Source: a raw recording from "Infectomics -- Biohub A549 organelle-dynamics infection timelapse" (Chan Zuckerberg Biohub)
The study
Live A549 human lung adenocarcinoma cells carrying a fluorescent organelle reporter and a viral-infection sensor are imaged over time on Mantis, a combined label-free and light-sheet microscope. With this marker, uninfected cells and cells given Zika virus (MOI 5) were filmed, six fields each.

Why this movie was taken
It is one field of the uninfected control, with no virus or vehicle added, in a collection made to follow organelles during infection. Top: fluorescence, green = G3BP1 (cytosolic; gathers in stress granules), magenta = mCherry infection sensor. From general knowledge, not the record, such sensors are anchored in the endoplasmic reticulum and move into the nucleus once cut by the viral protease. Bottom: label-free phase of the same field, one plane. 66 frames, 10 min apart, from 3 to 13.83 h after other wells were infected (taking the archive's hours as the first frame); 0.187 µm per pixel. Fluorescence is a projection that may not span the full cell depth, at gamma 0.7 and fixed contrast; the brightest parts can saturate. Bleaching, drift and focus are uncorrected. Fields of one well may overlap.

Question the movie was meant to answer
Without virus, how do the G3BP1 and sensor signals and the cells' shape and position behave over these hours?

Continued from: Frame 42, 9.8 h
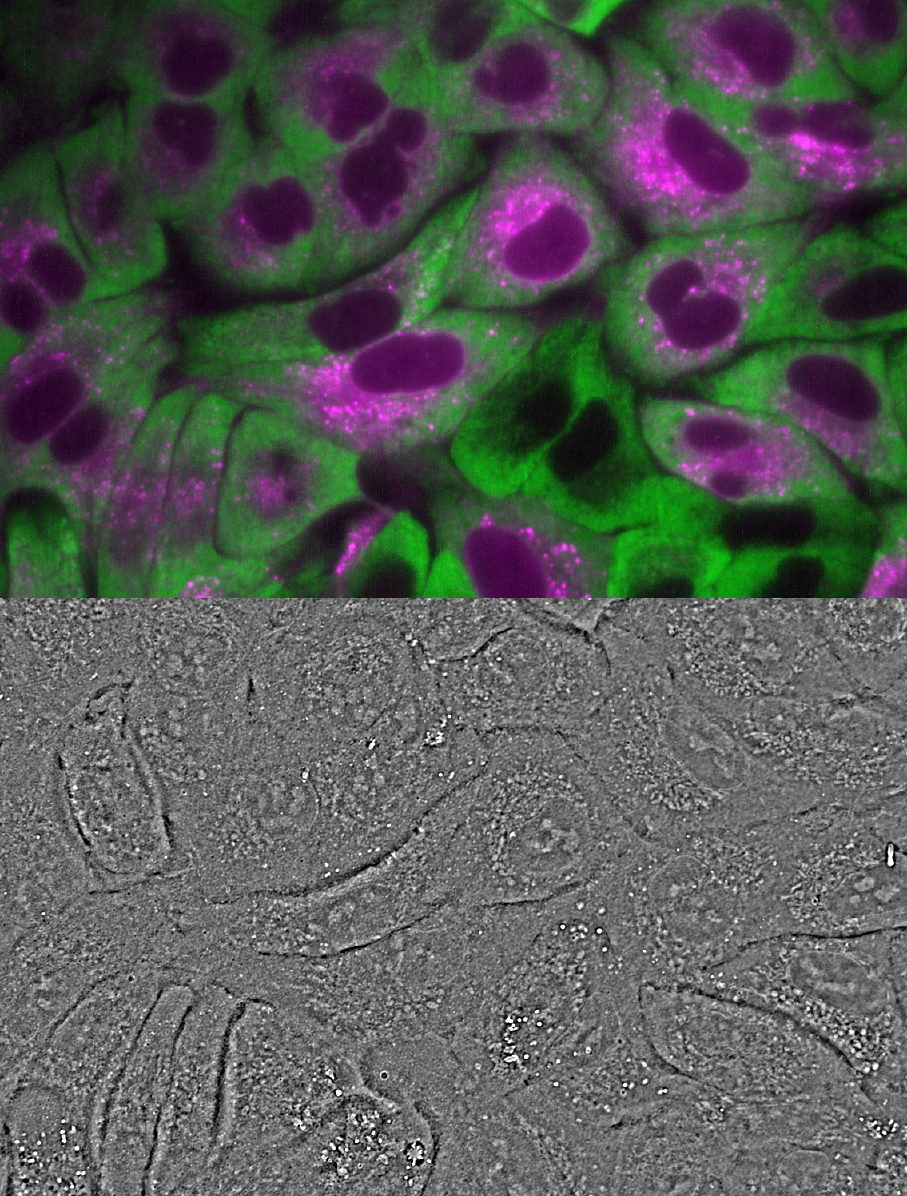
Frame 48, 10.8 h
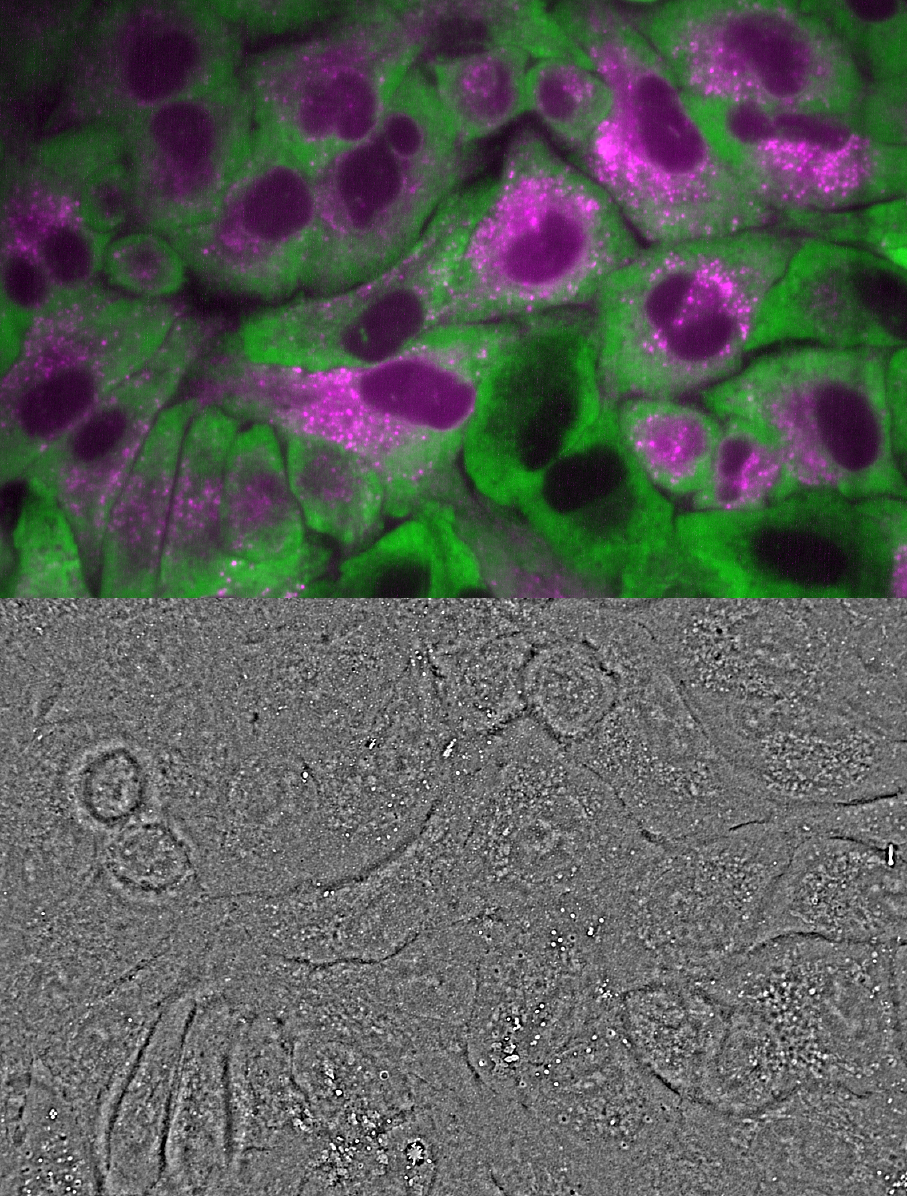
Mitosis picks up: four cells divide, and at 10.8 h all the daughters are flattening or still rounded. The cell beside the slender cells, already in probable prometaphase at 9.8 h, shows a bent G3BP1-poor bar, probably a metaphase plate, at 10.0 h and gives two cells by 10.2 h.

The cell with one large and one small nucleus loses both by 10.3 h, and two daughters follow by 10.5 h. Both nuclei apparently fed one division; the daughters differ in size, and the smaller re-forms a lobed nucleus, so unequal chromosome segregation is possible. Sensor puncta reach both.

A top cell shows a G3BP1-poor ring at 10.5 h, probably chromosomes around a spindle seen end-on, then separates by 10.7 h. The compact left-hand cell rounds and divides over the same period, so its earlier contraction may have preceded mitosis.

G3BP1 forms no obvious stress granules, and nuclear sensor shows no clear sustained rise.

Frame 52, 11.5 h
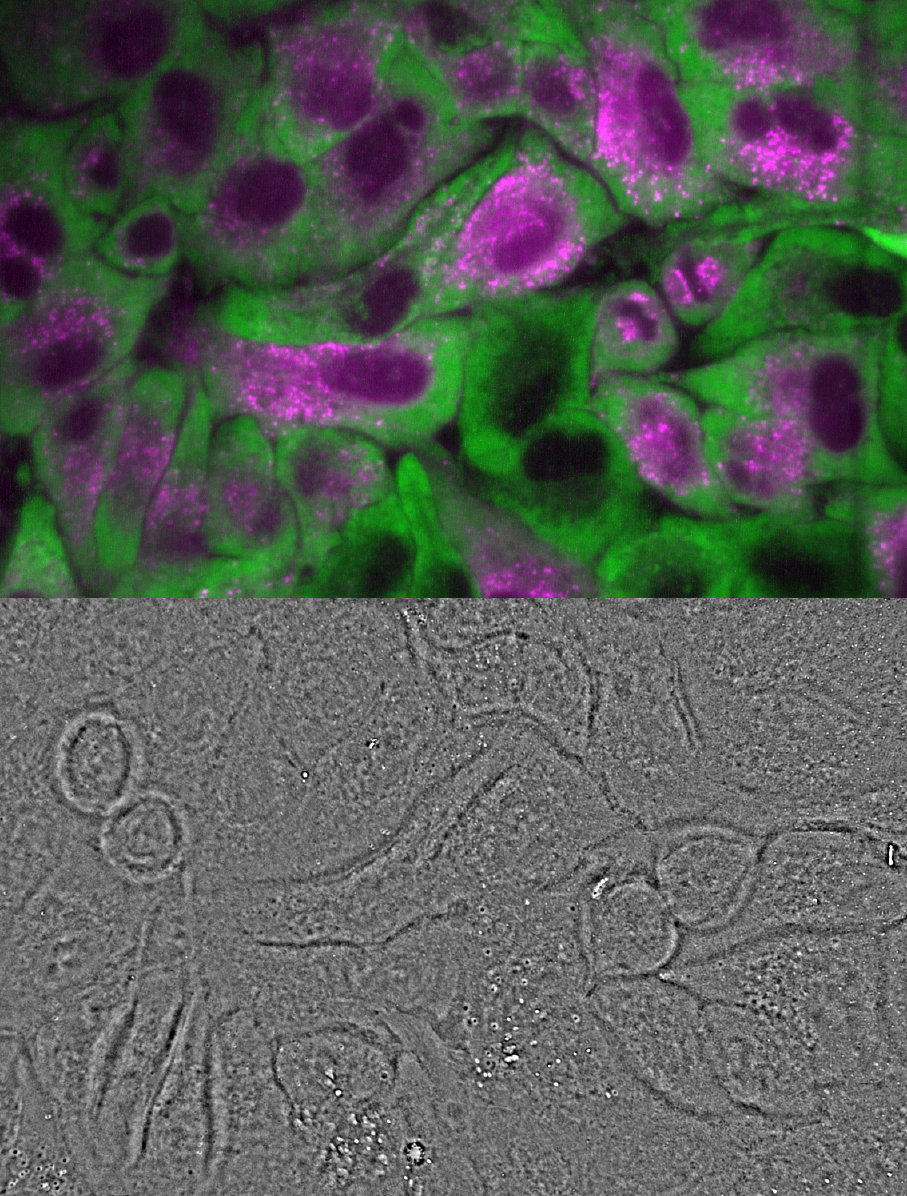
The right-hand cell with the bilobed nucleus divides, so both lobes feed a single mitosis. Its nucleus is intact at 11.2 h. By 11.3 h the margins have drawn in, and sensor puncta flank a G3BP1-poor band, probably chromosomes at metaphase or very early anaphase. By 11.5 h two rounded daughters share the puncta. Each holds a G3BP1-poor chromosome mass, and in one a thin sensor line borders its sister-facing side, perhaps ER-bound sensor wrapping chromosomes as the envelope re-forms. G3BP1 specks in the vacated gap are probably retraction remnants.

The earlier daughters below spread rapidly, with puncta increasingly overlying their nuclei. The left-hand pair regains G3BP1-excluding nuclei but stays rounded in phase, so nuclear reassembly can precede re-spreading.

In the high-sensor cell above centre, sensor increasingly covers part of the nucleus. Its patchiness favours overlying organelles over nuclear import, though focus may contribute, since other nuclei also blur. G3BP1 forms no obvious stress granules.

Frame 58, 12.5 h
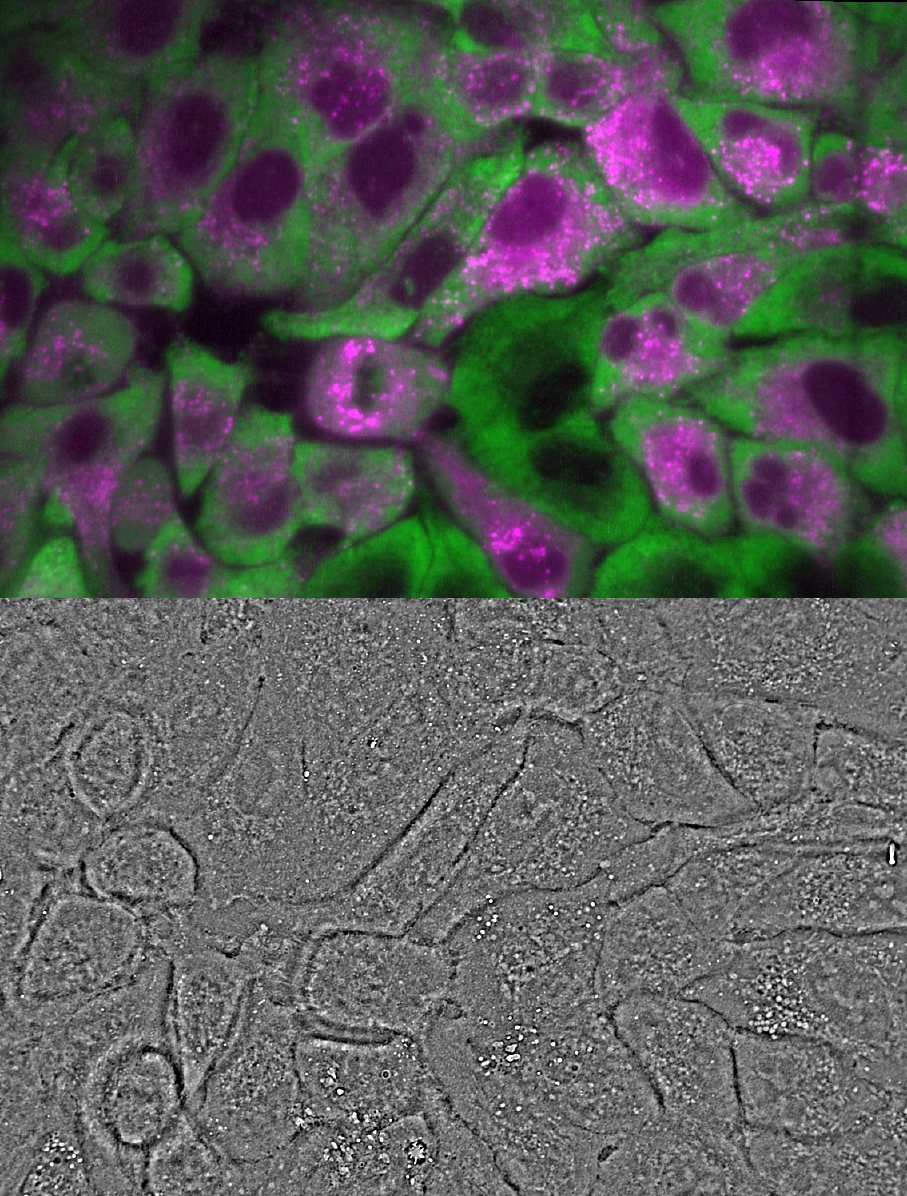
Another round of mitosis runs through the sheet. In the elongated cell left of the low-sensor pair, sensor puncta gather around an intact nucleus through 12.2 h and then overlap a mottled nuclear area at 12.3 h, probably as the envelope breaks down. By 12.5 h the cell has retracted its ends, and puncta surround a G3BP1-poor bar, consistent with a metaphase plate.

The two-lobed upper-right cell rounds by 11.8 h and yields two daughters by 12.0 h, again both lobes through one division. One slender cell rounds at 11.7 h and is two bodies by 11.8 h, and a left-edge cell probably divides too. At 12.5 h two more cells at the left have rounded and lost their clear nuclei, so they are probably entering mitosis.

In a daughter of the bilobed cell, the C-shaped nucleus becomes several lobes, with puncta in the cleft. This suggests reassembly around a centrosome and its organelles, with no need for missegregation.

In the high-sensor cell the nucleus re-emerges as puncta shift below it, supporting overlying organelles over nuclear import. G3BP1 forms no obvious stress granules. The abrupt change in the final step is partly a shift of the whole field by about 3 µm, on top of the real rounding.

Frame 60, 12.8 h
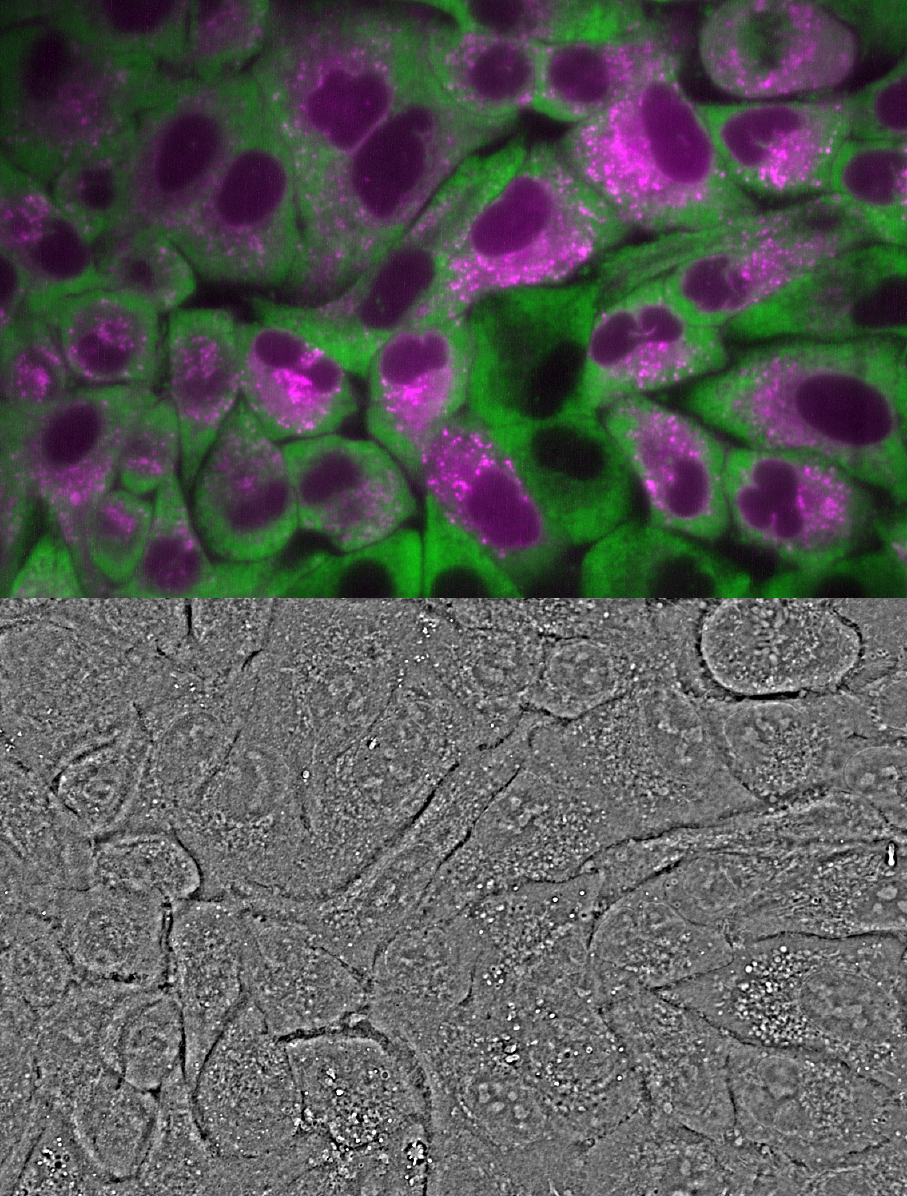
The elongated sensor-positive cell completes mitosis, as its metaphase appearance predicted. By 12.7 h its daughters lie apart across an empty gap, with nuclei already re-forming and sensor puncta concentrated beside and partly over them. By 12.8 h both spread, narrowing the gap, and their larger nuclei are deeply notched with puncta packed into or below the clefts. A second pair repeating this arrangement strengthens the idea that chromatin reassembles around the centrosomal region and its organelles.

Two rounded cells at the left, each without a clear nucleus at 12.5 h, are probably replaced by pairs of smaller cells by 12.7 h. At the upper right, a large cell keeps its nucleus through 12.7 h, then rounds into a refractile body with G3BP1 entering the nuclear space around a G3BP1-poor band, probably its metaphase plate.

Many interphase nuclei sharpen together, which suggests better focus rather than sensor import. G3BP1 forms no obvious stress granules.

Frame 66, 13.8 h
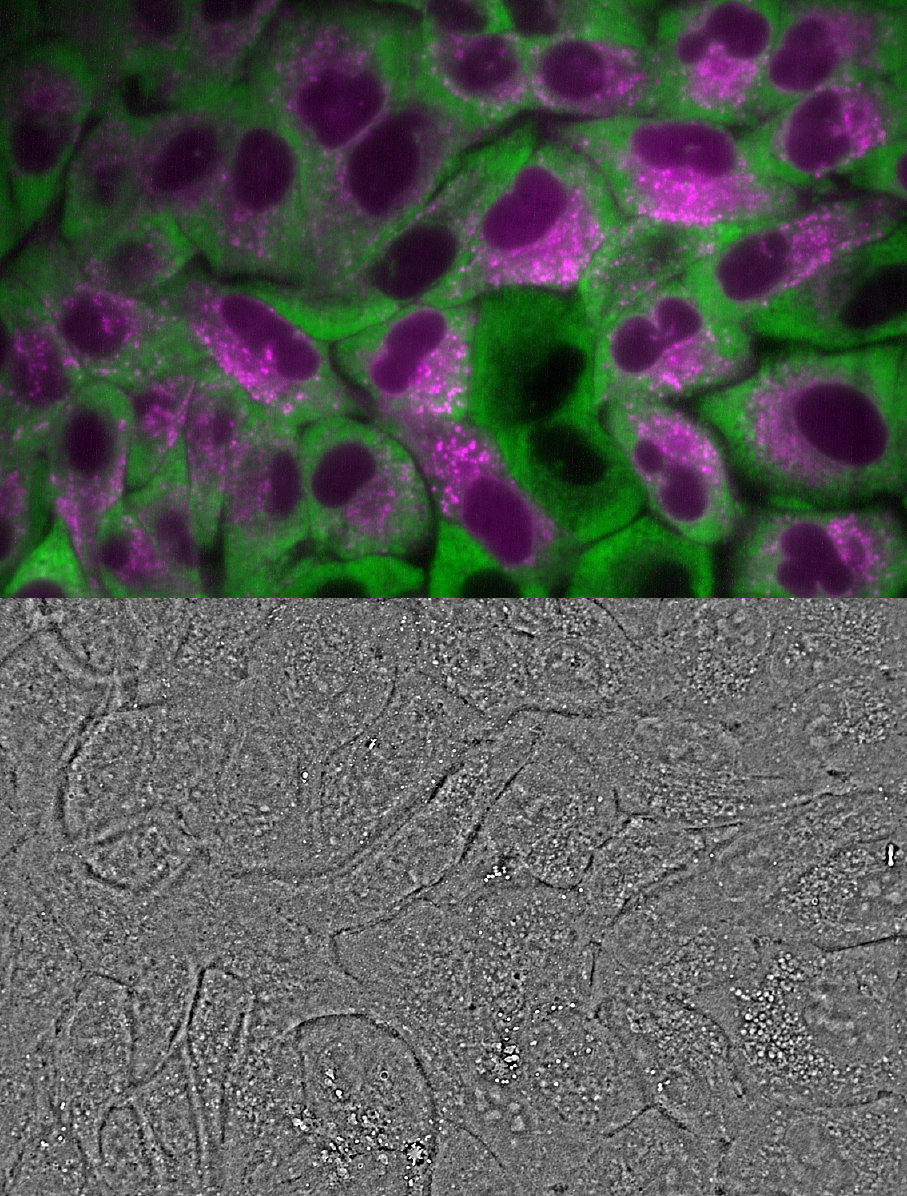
The upper-right metaphase cell divides, and afterwards the sheet mainly re-spreads, with no clear new mitosis. Two separate daughters replace it by 13.0 h and quickly lose their strong phase outlines. Both regain G3BP1-excluding nuclei, one lobed with sensor puncta packed below its cleft. The rounded cells at the left also flatten, as expected when cortical tension falls and adhesions re-form.

The daughters of the elongated sensor-positive cell lose most of their deep nuclear notches within about an hour, one becoming a long, smoother oval as its cell stretches. Other nuclei stay lobed, so smoothing probably depends on local mechanics as well as time since division. At the lower right, one daughter of the cell that had one large and one small nucleus again has a small nuclear body beside its main nucleus, either a lobe or a micronucleus, and its sister has a deeply lobed nucleus; the mother's abnormality may have been passed on. In the high-sensor cell above centre, the nucleus turns and the puncta settle beneath it.

To the end, G3BP1 remains diffuse without obvious stress granules, and nuclear sensor shows no sustained rise: without virus, division and motility dominate the changes here.

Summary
These A549 cells keep dividing, migrating and re-spreading. Open gaps shrink from about a fifth of the field at 3.0 h to about 3% by 6.8 h, and the sheet stays nearly closed to 13.8 h. Divisions cluster at about 3.0–6.3 h and 9.8–13.0 h, with one at 7.3–7.7 h. Cells retract and round, and G3BP1 floods the former nuclear space as the envelope breaks down. Chromosomes then appear as G3BP1-poor bars or rings. Daughters regain G3BP1-excluding nuclei and flatten, probably as cortical tension falls and adhesions re-form. Between these waves, especially 8.2–9.7 h, cells mostly exchange contacts, while nuclei turn, lobe and smooth.

G3BP1 stays diffuse in the cytosol, as expected without translational arrest. Sensor puncta, probably lysosomes or late endosomes, surround the spindle during mitosis, pass to both daughters and gather beside the new nuclei, probably by dynein-driven transport toward centrosomes. A fainter sensor haze is kept out of the spindle that G3BP1 enters, so it is probably ER-bound. Dim nuclear sensor persists in most sensor-positive cells; it may be a small soluble pool or haze from ER above and below.

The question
The movie answers this clearly. G3BP1 forms no obvious stress granules from 3.0 to 13.8 h, even through division; small granules could escape a projection. Small bright G3BP1 spots do not increase here, whereas they roughly double in an infected field. The brightest G3BP1 cells dim by about a third on the display, and by a fifth to a third in another control and an infected field, so bleaching or acquisition is likelier than biology. Typical nuclear sensor stays near its starting level, while in the infected field the brightest tenth of nuclei more than double by about 9.8 h. The whole sensor background steps at 5.3, 8.3 and 13.5 h in all the wells compared, so small changes across those times mean little. In the high-sensor cell, brightening peaks near 11.8 h under overlying puncta and is gone by 12.8 h. Shape and position change greatly: compare 3.0, 6.8 and 13.8 h, with divisions at 4.3–4.5 and 10.2–10.8 h.

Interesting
First, many daughters re-form lobed nuclei, often with puncta in the cleft (12.8 h). Some swing between lobed and smooth (5.2–8.0 h), and a nucleus about three hours past division notches afresh (8.7–9.0 h). This could reflect reassembly around centrosomes, then mechanical load; in HeLa cells, mislocalised microtubules at reassembly make nuclei lobed (PMC4350100). Recurrence is well supported, the cause only moderately. Lamin, centrosome and chromatin markers, with actomyosin inhibition, would test it; missegregation remains possible.

Second, a cell with one large and one small nucleus divides into unequal daughters (10.3–10.8 h); by 13.8 h one has a small nuclear body beside its main nucleus and the other a deeply lobed one. Both nuclei probably joined one spindle, perhaps carrying extra chromosomes or a micronucleus. Confidence is low to moderate; live DNA and kinetochore labels, then single-cell karyotyping, would tell.

Third, some cells pass from intact nucleus to anaphase in a single frame (4.2–4.3 h), and most of the field seems to divide within eleven hours. Control cells of another lung cancer line spend about 30 min in mitosis (PMC7893169), so the true interval is probably longer than ten minutes throughout, rather than mitosis being unusually fast. I am fairly confident; acquisition timestamps, or a histone reporter filmed every minute, would settle it.

